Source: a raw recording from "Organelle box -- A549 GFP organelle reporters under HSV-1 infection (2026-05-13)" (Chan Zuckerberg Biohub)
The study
Live human lung adenocarcinoma cells (A549), each well carrying one of eight GFP-tagged organelle markers, are filmed uninfected or after adding mCherry-tagged herpes simplex virus 1 (HSV-1) at MOI 3, to follow organelles during infection.

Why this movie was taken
It is one of 16 infected fields (well B2) for the Golgi marker GOLGA2; 9 uninfected fields (well A2) are the control. It was not selected for its content. Four panels show one field: top left, GFP-GOLGA2 (Golgi apparatus); top right, label-free phase reconstructed from brightfield, one plane; bottom left, the virus's mCherry, which fills infected cells, one plane; bottom right, Hoechst (DNA), one plane. Spinning-disk confocal, 0.352 µm per pixel. There are only 8 frames, at 0, 3, 6, 9, 12, 15, 18 and 21 h after virus addition, so cells can move, divide or detach unseen between frames. GFP is a maximum projection that may miss part of the cells' depth. Fluorescence is shown at gamma 0.7 with fixed contrast, and the brightest parts can saturate. Bleaching, drift and focus are uncorrected. Fields of one well may overlap and are not independent replicates.

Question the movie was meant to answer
Do the GOLGA2 signal, cell shape, viral mCherry and DNA stain change over 21 h after virus addition, and if so when and in which cells?

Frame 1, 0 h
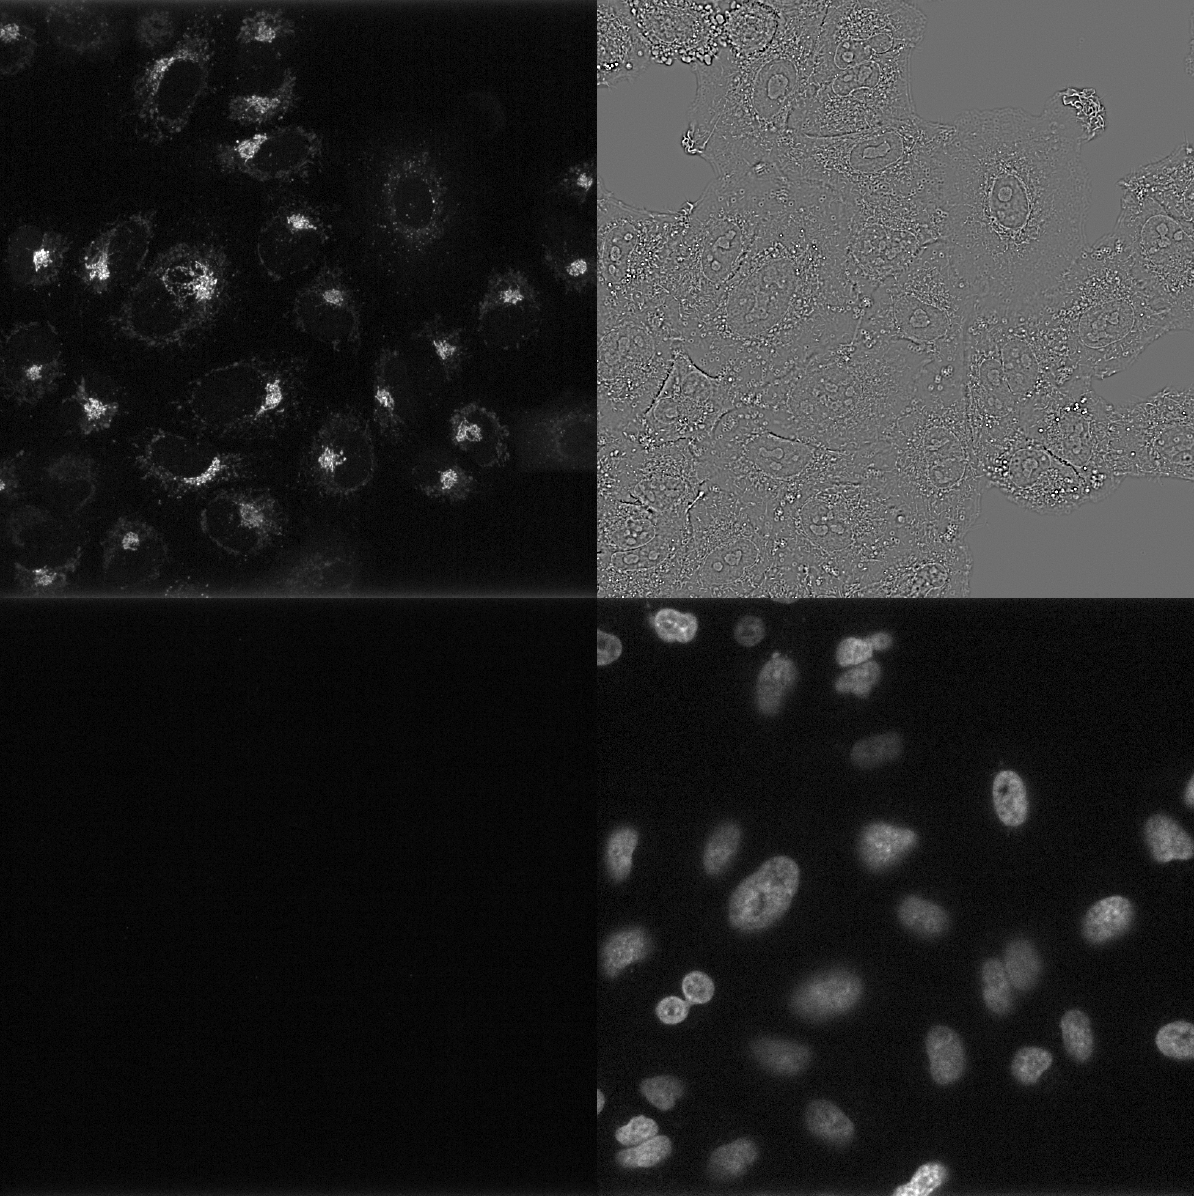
These A549 cells, an epithelial-like line from lung adenocarcinoma, are still in their uninfected working state, which is the baseline for everything that follows. GOLGA2 (GM130) is a cis-Golgi matrix protein that helps tether vesicles and link stacks into a ribbon, which microtubules and dynein normally hold near the centrosome. Most cells show that arrangement: a compact GOLGA2 cluster or crescent against one side of the nucleus, with fainter puncta around it. Golgi form already varies, though. One large, thinly spread cell at the edge of the patch carries only scattered perinuclear puncta, and uninfected wells contain similar cells, so dispersed GOLGA2 alone cannot be taken as a sign of infection.

The cells lie flat in contiguous patches with open gaps, and their nuclei are mostly smooth ovals with textured Hoechst staining and nucleoli visible in phase. Two small, round, touching nuclei share one GOLGA2 cluster, so they probably belong to one binucleate cell, though recent daughters are possible.

HSV-1 must enter, deliver its DNA to the nucleus and express its genes before mCherry can accumulate; no cell shows it yet. At MOI 3, Poisson statistics predict that about 95% of cells receive at least one infectious unit, if the titre holds for A549. In other cells, HSV-1 builds nuclear replication compartments, displaces host chromatin and fragments the Golgi, whose membranes it uses for envelopment and egress. The movie tests whether that happens here.

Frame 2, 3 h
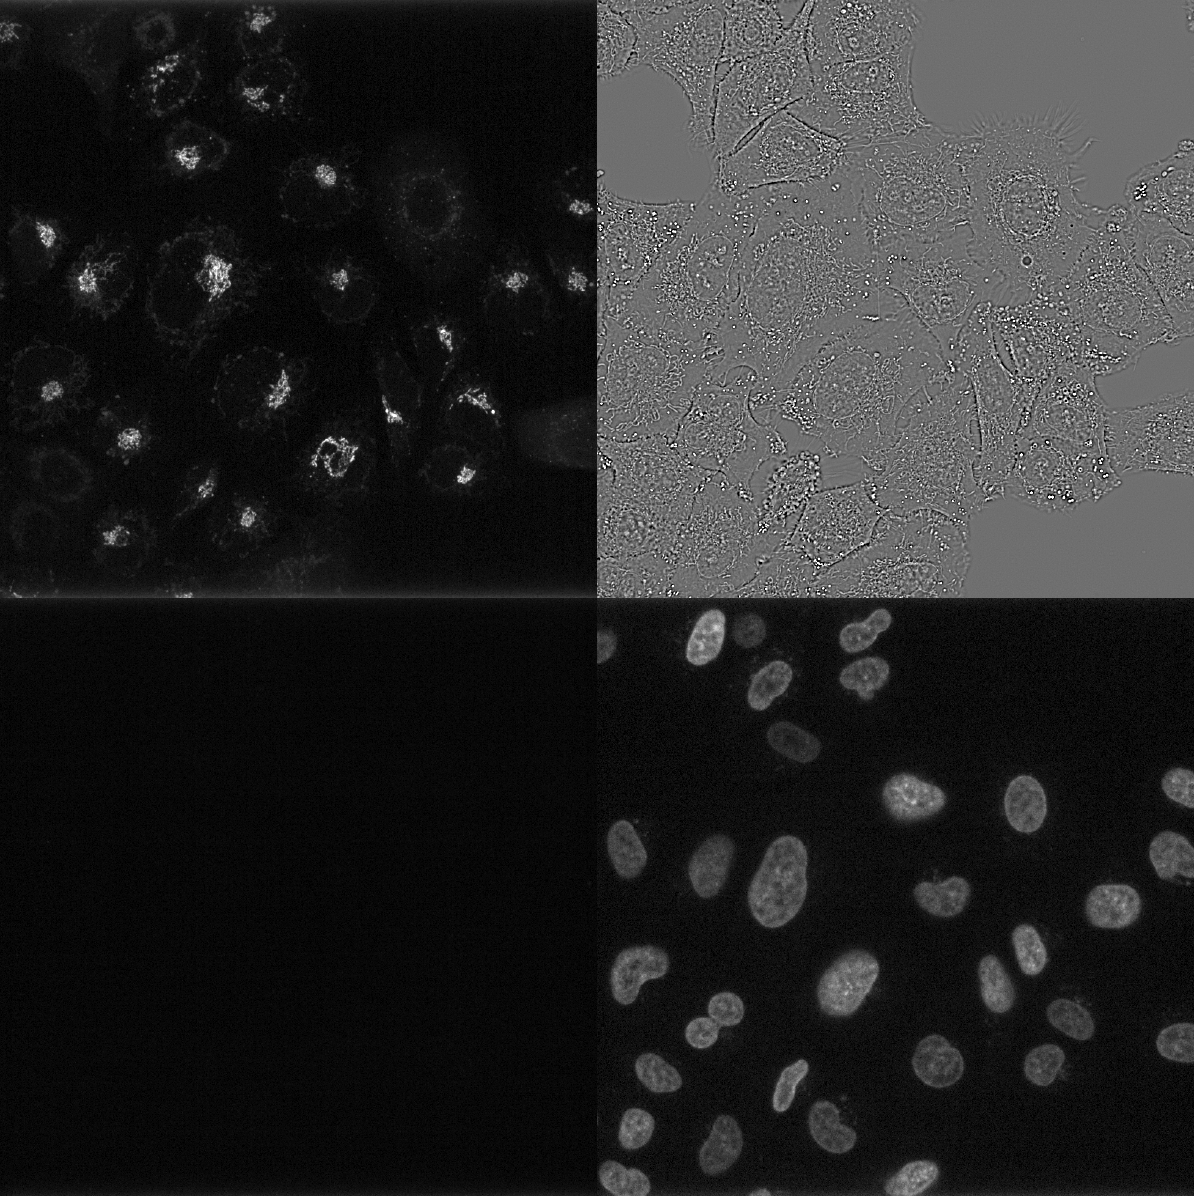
At 3 h the cells still behave like a healthy, motile epithelial-type layer, with no detectable viral mCherry. Viral entry and early gene expression could be under way unseen, since the reporter must be made and its fluorophore must mature.

GOLGA2 remains mostly in compact clusters, so there is no general Golgi dispersal. Individual ribbons have been rearranged: one cell's cluster has opened into a loop over its nucleus, and another has become a crescent, which ordinary Golgi remodelling could explain. Several kidney-shaped nuclei hold GOLGA2 in their notch, probably where the centrosome and its microtubules sit against the nuclear envelope. The cells have shifted and changed outline but still cover about 80% of the field, as at 0 h, so no general retraction has begun. Only the spread edge cell shows fine fibres, probably retraction fibres, along its free margin.

Nuclei keep textured chromatin; their crisper rims mainly reflect better focus. The small nuclear pair still touches and shares one GOLGA2 cluster, which supports one binucleate cell.

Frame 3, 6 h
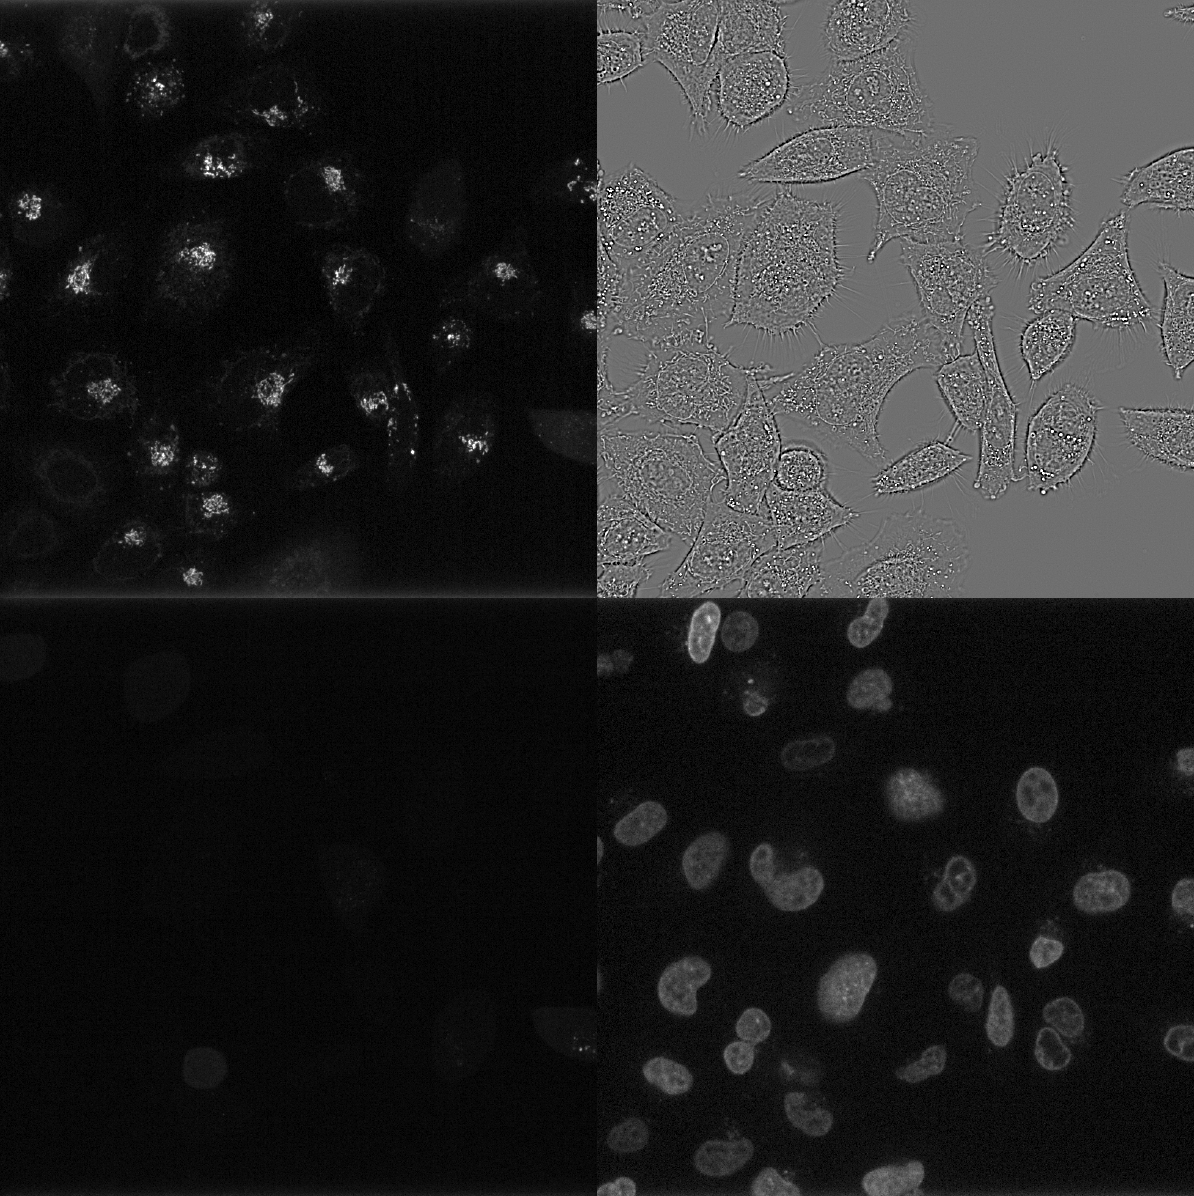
The infection becomes visible in this interval, and the cell layer starts to lose its spread form. Viral gene expression is under way in about 12 cells: mCherry faintly fills seven and is barely above background in about five more. In the most advanced of them it already forms small foci, mostly over the nucleus, so viral protein is probably gathering there. In several, Hoechst now outlines the nuclear rim and thin internal strands around dark interiors, as expected if growing replication compartments push host chromatin aside; enlarged nucleoli could account for some dark areas. Other mCherry-positive cells have rounded, leaving their nuclei poorly resolved in this plane.

Cell cover falls from about 81% to 70% of the field as cells narrow, open gaps and leave retraction fibres. The large spread cell contracts and is among the barely positive ones, but several retracted cells have no detectable mCherry. They may be infected below detection, with actin and adhesions already altered. One large nucleus has become deeply lobed around its GOLGA2 cluster, probably as its cell contracted.

GOLGA2 is looser and clumpier in some mCherry-positive cells, but also forms a string of puncta in a narrow mCherry-negative cell. Most clusters persist, so Golgi breakup has barely begun.

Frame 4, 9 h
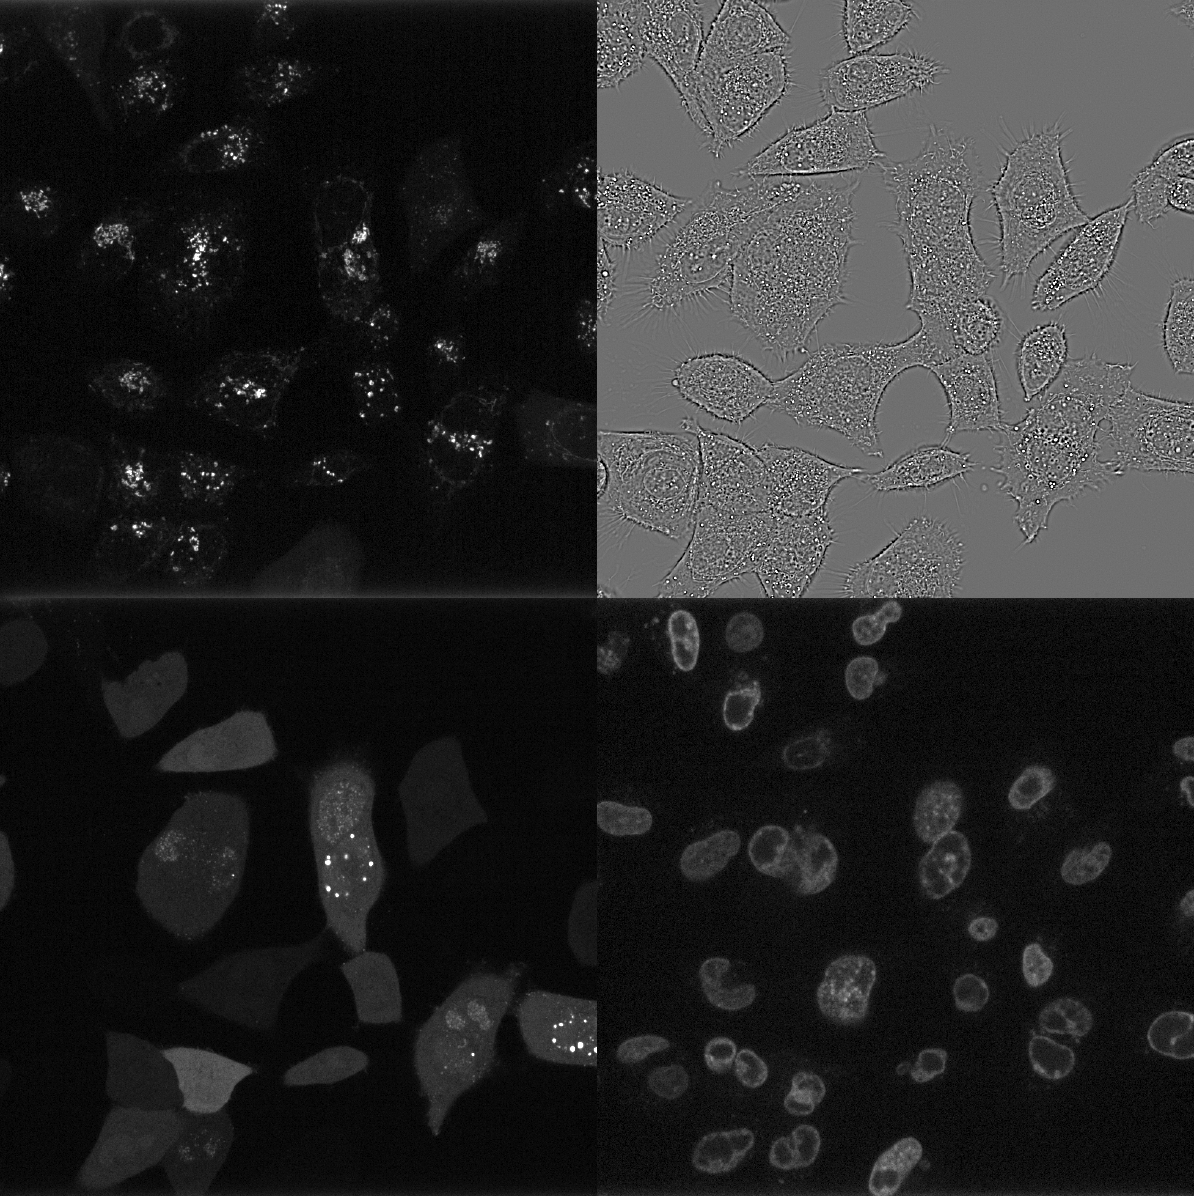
Viral gene expression now spreads and intensifies: mCherry fills about 17 cells, unevenly, as expected if infections started or progressed at different times. In advanced cells, granular patches and bright foci largely overlap nuclei. These probably mark viral protein gathering at replication or capsid-assembly sites, though the tagged protein is unspecified. More nuclei are hollow, with Hoechst confined to the rim and thin strands; the nucleus that was lobed at 6 h now shows two rounded lobes, each with granular mCherry.

GOLGA2 breaks up abruptly: the field's clusters go from about 60 pieces to about 126, and their typical size nearly halves. Coarse, separated puncta fill many mCherry-positive cells while several negative neighbours keep compact clusters. Some negative cells are dispersed too.

Two neighbours have probably fused. At 6 h they were separate and only one was mCherry-positive; now one continuous outline encloses both nuclei, with equal mCherry in the cytoplasm at either end. HSV-1's gB drives cell-cell fusion to a strain-dependent extent (PMC10892784).

One narrow cell with almost no diffuse mCherry carries fine puncta, several along its nuclear rim.

Retraction is not one-way: two rounded infected cells have flattened and another has respread with a ragged margin, while others round, so cell cover dips only slightly, to about 68%.

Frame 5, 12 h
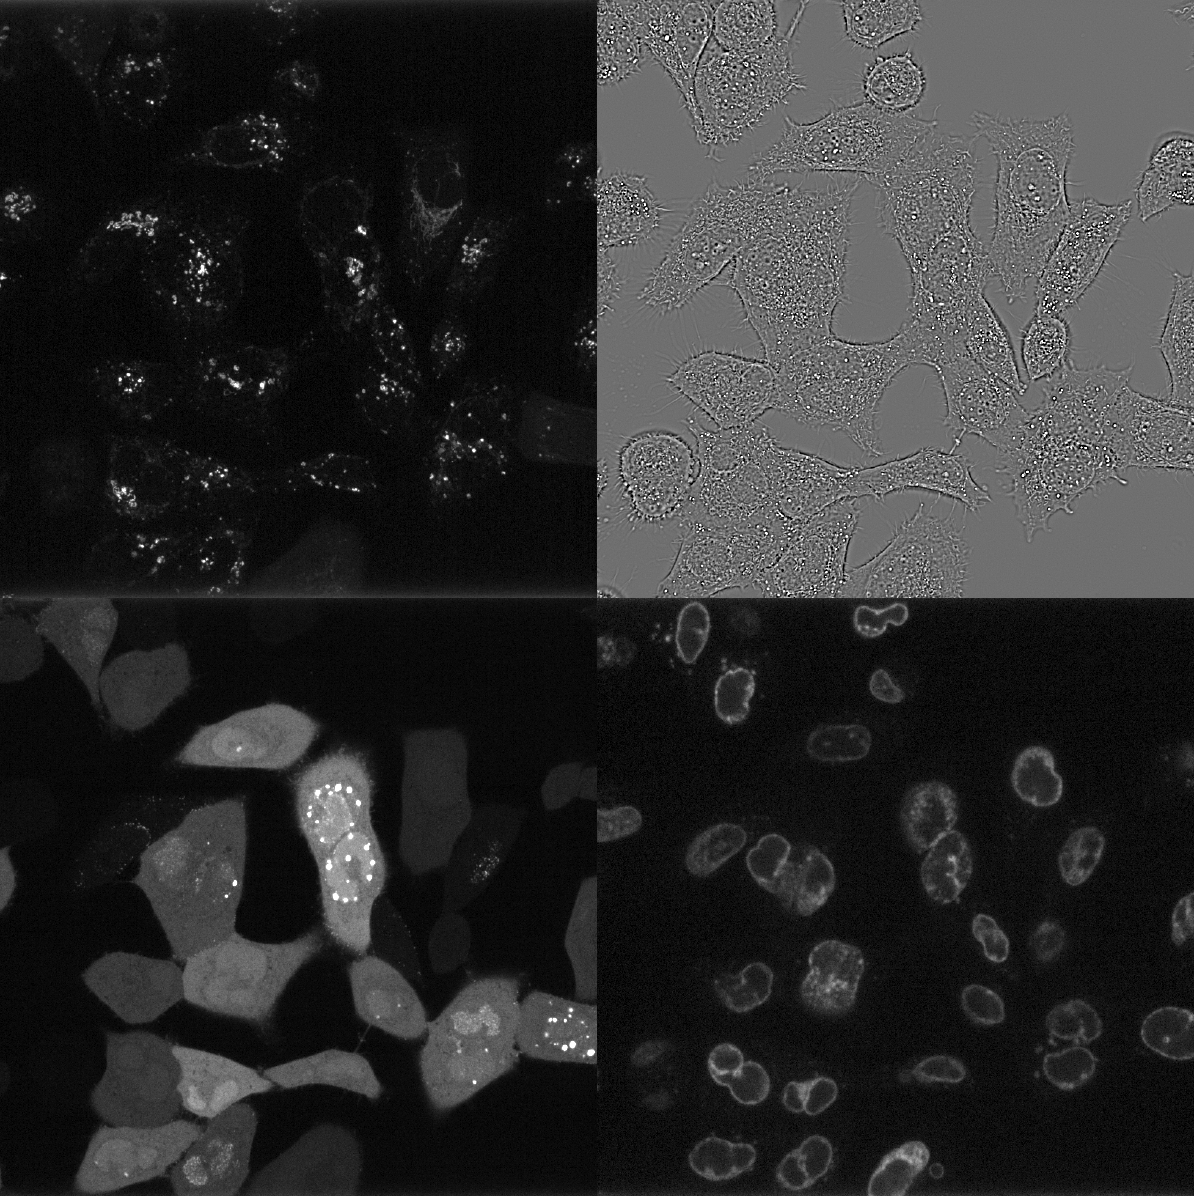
Infection is now moving into its late phase in many cells: viral mCherry brightens and reaches roughly 25 cells, some only faintly. In several, mCherry is enriched in large nuclear domains, matching the Hoechst-poor interiors, so viral protein probably accumulates in expanded replication compartments. In the fused pair, bright foci that were mainly at one nucleus now ring both, and the cytoplasm stays almost equally bright at either end, as expected if both nuclei draw on one shared pool of viral protein. The rim position suggests assemblies near the nuclear envelope; if the tag is on the capsid protein VP26, it could also mark nuclear aggregates (PMC3432071).

The narrow cell that had only puncta at 9 h is now filled with mCherry. Three other cells with little diffuse mCherry carry fine puncta: along the nuclear rim beside the GOLGA2 band in one, over the nucleus in another, and at the margin of a third. These could be incoming particles from neighbours or early viral assemblies.

GOLGA2 scatters further in many infected cells, while a compact band persists in one of these puncta-bearing cells. One faintly mCherry-positive cell shows a fibrous, perinuclear GOLGA2 network and a larger, hollow nucleus.

Two cells with little or no mCherry round up while several infected cells stay spread, so rounding does not track reporter level.

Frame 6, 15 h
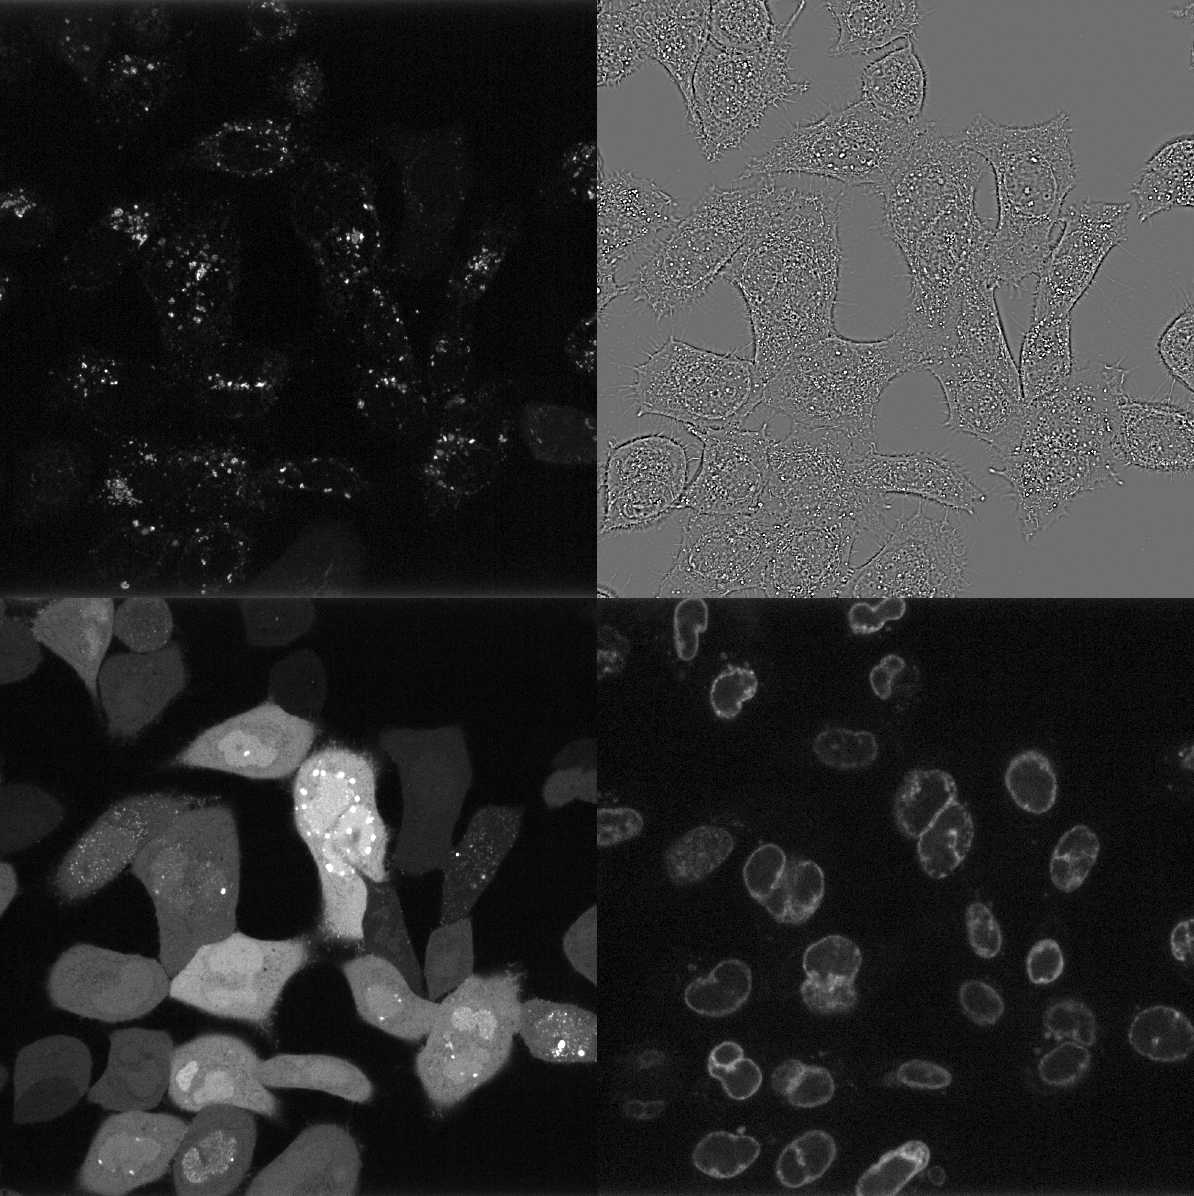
Infection now reaches almost every cell in the field, while cells infected earlier go deeper into late gene expression. The puncta-bearing cells of 12 h now carry diffuse mCherry as well: it rises about eightfold in the elongated one, which also holds more puncta, but only about 1.5-fold in the one with puncta over its nucleus. Puncta thus preceded bulk expression, which fits particles arriving from infected neighbours, although early assemblies remain possible. In advanced cells, nuclear mCherry domains grow and merge into lobed areas and more nuclei look hollow in Hoechst, as expected of expanding replication compartments, which start small and coalesce (PMC6832731).

The two cells rounded at 12 h are now mCherry-positive; one has flattened into a polygon and the other has partly spread. With the 6–9 h reversals, this suggests a transient contraction around the start of viral expression rather than death.

GOLGA2 becomes finer and more scattered, forming perinuclear rings of puncta in some cells. The fibrous network is hard to see in the dim cell, whose mCherry has not changed.

In the bright pair, a cleft notches the outline beside one nucleus, but cytoplasmic mCherry is still almost equal at both ends, so a shared cytoplasm remains the better reading.

